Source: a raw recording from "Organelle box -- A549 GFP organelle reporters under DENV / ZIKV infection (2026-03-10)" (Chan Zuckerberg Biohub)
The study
Live human lung adenocarcinoma A549 cells, each well carrying one GFP-tagged organelle marker, were imaged in 3D every 6 h on a spinning-disk confocal. Conditions were two uninfected wells, dengue virus and Zika virus.

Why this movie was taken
It is one of many fields in a systematic collection pairing organelle reporters with label-free imaging during infection; nobody chose it for what it shows. This field is from dengue well C1. Left panel: GFP-tagged NPM1, a nucleolus marker, as a maximum projection that may not span the whole cell depth, shown with gamma 0.7; the brightest parts can saturate. Right panel: one plane of label-free phase reconstructed from brightfield. No channel reports which cells are infected. There are 4 frames, at 0, 6, 12 and 18 h after the first; filming began a few hours after virus was added, dose not given. The caption lists "2" under frames with no cells in focus, shown black; whether this is a frame number or a count is unclear. Scale 0.353 µm per pixel. Cells can move, divide or detach unseen between frames. Bleaching, drift and focus were not corrected.

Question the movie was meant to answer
Do the NPM1 signal, the nuclei or cell shape and number change over 18 h in a dengue-exposed well, and if so, how?

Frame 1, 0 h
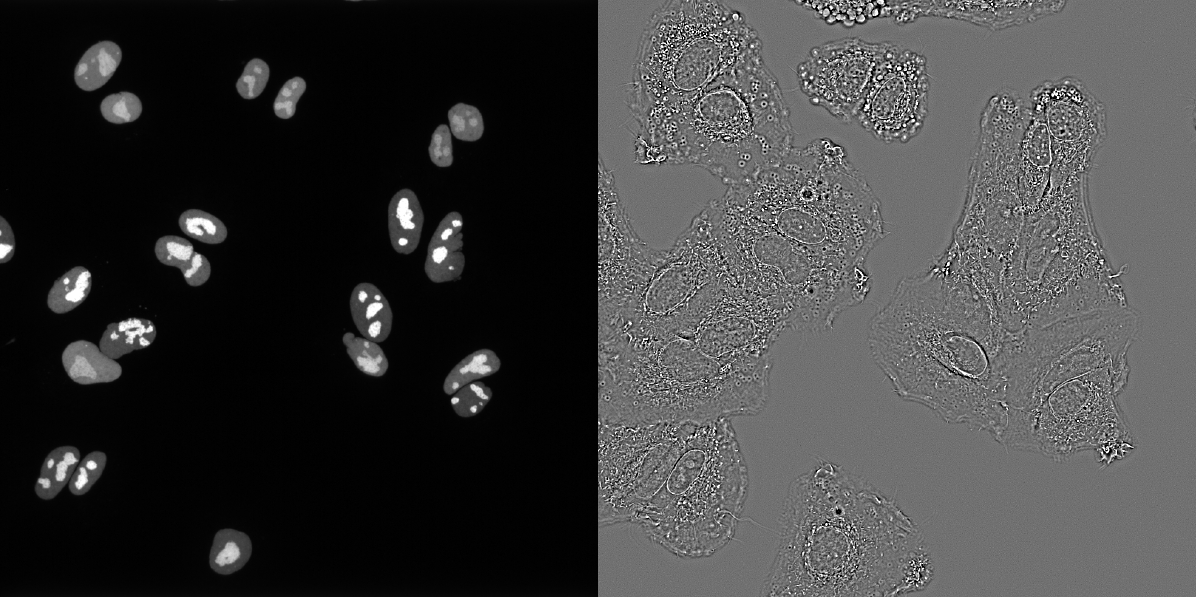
These A549 lung carcinoma cells are making ribosomes, and GFP-NPM1 shows where. NPM1 is known to concentrate in the nucleolus's outer granular component, where it forms a liquid-like meshwork with rRNA and ribosomal proteins as subunits are assembled. It exchanges with a nucleoplasmic pool, and in other work actinomycin or oxidative stress shifts NPM1 into the nucleoplasm (PMC5133708). Dengue replicates its RNA in the cytoplasm, but its capsid can enter the nucleus and nucleoli (PMC3164731), so the movie asks whether nuclear organisation changes too.

At this start, a few hours after virus addition, the cells already divide NPM1 in two ways. About two thirds of the roughly 22 nuclei hold irregular nucleoli some four to seven times brighter than a dim nucleoplasm. The other seven, mostly in close pairs, have pale nucleoli only about twice as bright as a richer nucleoplasm. Uninfected wells of the same experiment contain both kinds, so reporter level, cell-cycle stage or clonal differences are likelier than infection. One strong-nucleolus cell carries a lacy, broken-up nucleolar cluster. Some nuclei are already misshapen: one waisted, one scalloped, one with a bleb.

Phase shows cells spread in small islands with granular cytoplasm; a compact pair near the top, with pale nucleoli, is packed with droplets or vesicles. Closely paired nuclei are probably recent sisters or binucleate cells, and no mitotic figure is evident.

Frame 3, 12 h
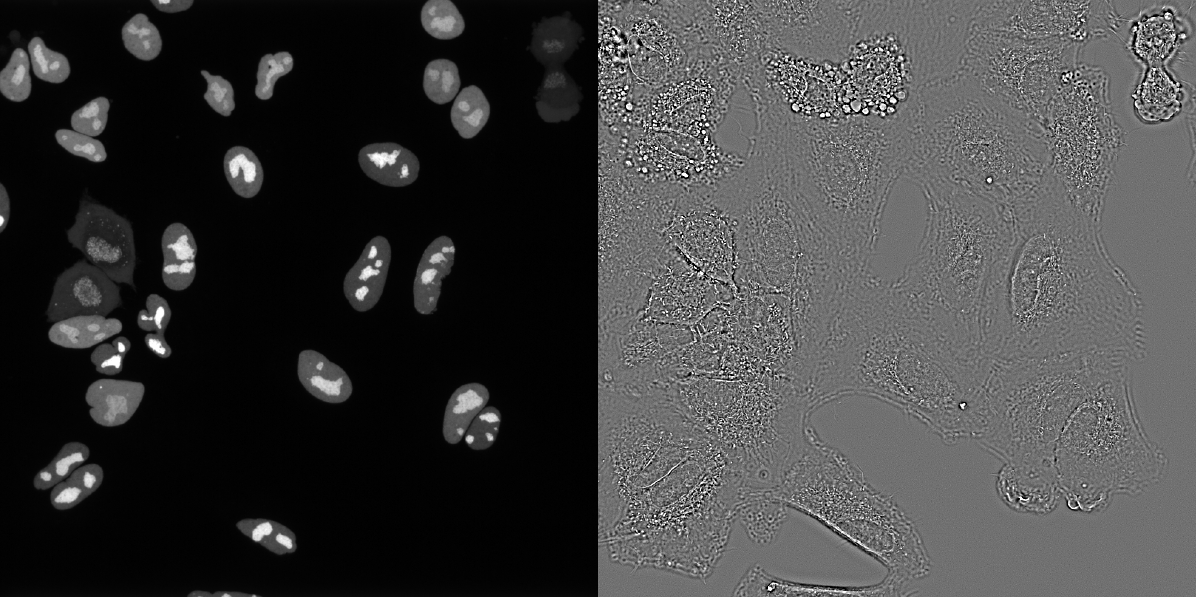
Some of these cells are dividing in the dengue-exposed well, and division best explains the most striking NPM1 change. At the upper right, a rounded pair joined by a narrow waist is in late cytokinesis: dim NPM1 fills both cells, and each holds a brighter granular patch, probably the chromosomes or reforming nucleus, since NPM1 belongs to the layer that coats mitotic chromosomes (PMC4032110). On the left, two neighbours, probably sisters slightly later in mitotic exit, have cytoplasmic NPM1, cytoplasmic puncta (clearest in one cell) and finely speckled nuclei. In other work, mitotic phosphorylation helps detach NPM1 (PMC11312075), which returns through prenucleolar bodies. Leakage from infection or stress is less likely, given their matched appearance and near-identical pairs in uninfected wells.

Nuclei rise from about 22 to just over 30, through division and perhaps immigration, and cells fill gaps. Most interphase cells keep compact nucleoli and roughly a third remain of the pale-nucleolus kind, so there is no field-wide NPM1 release. The droplet-packed pair persists, but its nuclei are now bent or tailed, probably squeezed by the droplets. Below the speckled pair, lobed nuclei, two parts apparently bridged, have bright nucleoli in a dim nucleoplasm and lie near the lacy nucleus's earlier place, so they may be its daughters. Their shape suggests missegregation or damage; uninfected cells also show lobed nuclei, so infection is not required.

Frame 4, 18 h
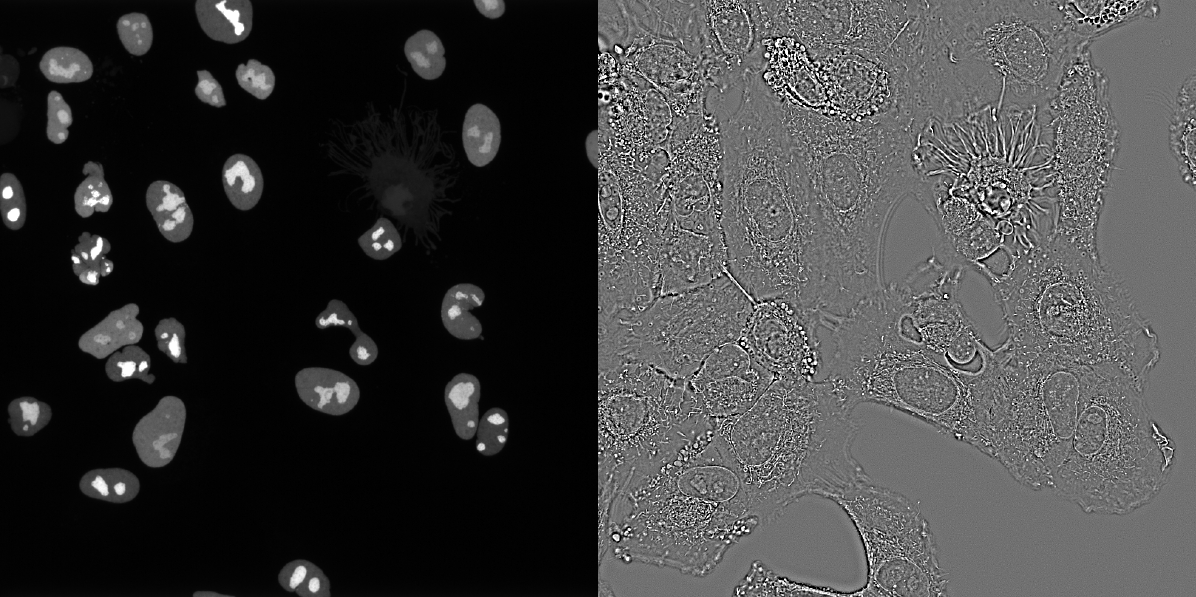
One cell has collapsed with its nucleoli gone, and it is more probably dying or detaching than dividing. Right of centre, thick wavy processes, probably retraction fibres, ring a shrunken, vacuolated body filled with dim NPM1, and a slightly brighter, nucleus-like patch lacks any nucleolus. Mitotic rounding fits poorly: the cell is not smoothly rounded and shows neither the dark chromosome gap of a rounded mitotic cell in an uninfected well nor the granular patches of late mitosis. Two large nuclei with compact nucleoli that lay nearby at 12 h have no clear match now, so one may belong to it. Two dim bodies at the left edge may be a dividing pair or dying cells.

The speckled pair is gone; near its place are two misshapen nuclei with bright nucleoli, one multilobed. They are probably the same cells, with NPM1 returned to nucleoli as mitotic exit predicts but nuclei abnormally shaped, perhaps through missegregation. A similar pair elsewhere in this well had the same outcome. A dumbbell-shaped and a C-shaped nucleus add to the irregularity. The upper-right pair cannot be followed.

Nuclei stay near 30, and most keep bright nucleoli. Just over a third are still the pale-nucleolus kind, suggesting a stable difference between cells rather than progressive NPM1 loss. Uninfected wells contain pale nucleoli, division pairs and lobed nuclei too, so none of those can be assigned to dengue.

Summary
GFP-NPM1 marks the nucleolar granular component, where ribosomal subunits are assembled, and is known to exchange with a nucleoplasmic pool. At 0 h about 22 nuclei fall into two kinds: two thirds have nucleoli some four to seven times brighter than the nucleoplasm, and a third have pale nucleoli only about twice as bright. The 6 h frame is empty, so that state was not observed.

By 12 h the A549 cells have reached just over 30 nuclei and filled gaps, through division and perhaps immigration. One pair, still joined by a waist, has NPM1 throughout both cells plus a granular patch in each, as late mitosis predicts. Two neighbours with cytoplasmic NPM1 and speckled nuclei are very probably in mitotic exit; uninfected wells contain near-identical pairs.

By 18 h the count stays near 30. Near the speckled pair's place are two misshapen nuclei with bright nucleoli, probably the same cells after NPM1 re-entry. Elsewhere a collapsed, vacuolated cell with radial fibres has diffuse NPM1 and no nucleolus; it is probably dying or detaching. Most interphase cells retain compact nucleoli, which suggests, but does not measure, continuing ribosome production.

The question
Partly. NPM1 does not leave nucleoli across the field: the pale-nucleolus kind makes up roughly a third of nuclei at all three times. Dispersal is confined to a few cells, dividing or leaving mitosis at 12 h and probably dying in one at 18 h. Nuclei increase from 22 to just over 30 by 12 h, then plateau; three uninfected fields also gain nuclei over 18 h. Cells spread into gaps. Misshapen nuclei exist from the start, and lobed, bridged, dumbbell or C-shaped ones become more evident at 12 and 18 h. Pale nucleoli, speckled pairs and lobed nuclei all occur without virus, so these features do not need dengue. A modest dengue effect remains possible: there is no infection marker, fields are few, gaps are 6–12 h, and saturation, focus and bleaching limit intensity comparisons.

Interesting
1. Misshapen nuclei cluster around the speckled pair at 12 and 18 h, near the lacy nucleus of 0 h. Because a similar speckled pair in another field of this well also ended as lobed nuclei, abnormal post-mitotic reformation is the leading guess; infection could add to it. The clustering is fairly clear, its cause uncertain. Image chromatin and lamin every few minutes, then stain for dengue antigen and compare with uninfected wells.

2. A close pair at lower right keeps contrasting nucleoli from 0 to 18 h: one broad, about four times the nucleoplasm, the other several compact bodies, about six times. At 18 h phase suggests one cytoplasm, but a line between the nuclei at 0 and 12 h could be a cell border. If binucleate, nuclei exposed to shared signals maintain nucleoli independently. Identity is likely, binucleation unsure. Test with a membrane dye, rDNA FISH and EU labelling of new RNA.

3. The droplet-packed pair persists, while its nuclei go from smooth outlines at 0 h, one already slightly kidney-shaped, to bent and tailed at 12 h, then partly recover by 18 h, one becoming rounder but notched. Droplets may indent them reversibly; cytoskeletal force or stress could too. Persistence is fairly sure, mechanism a guess. Combine lipid, endosome and lamin labels with blocked droplet formation.

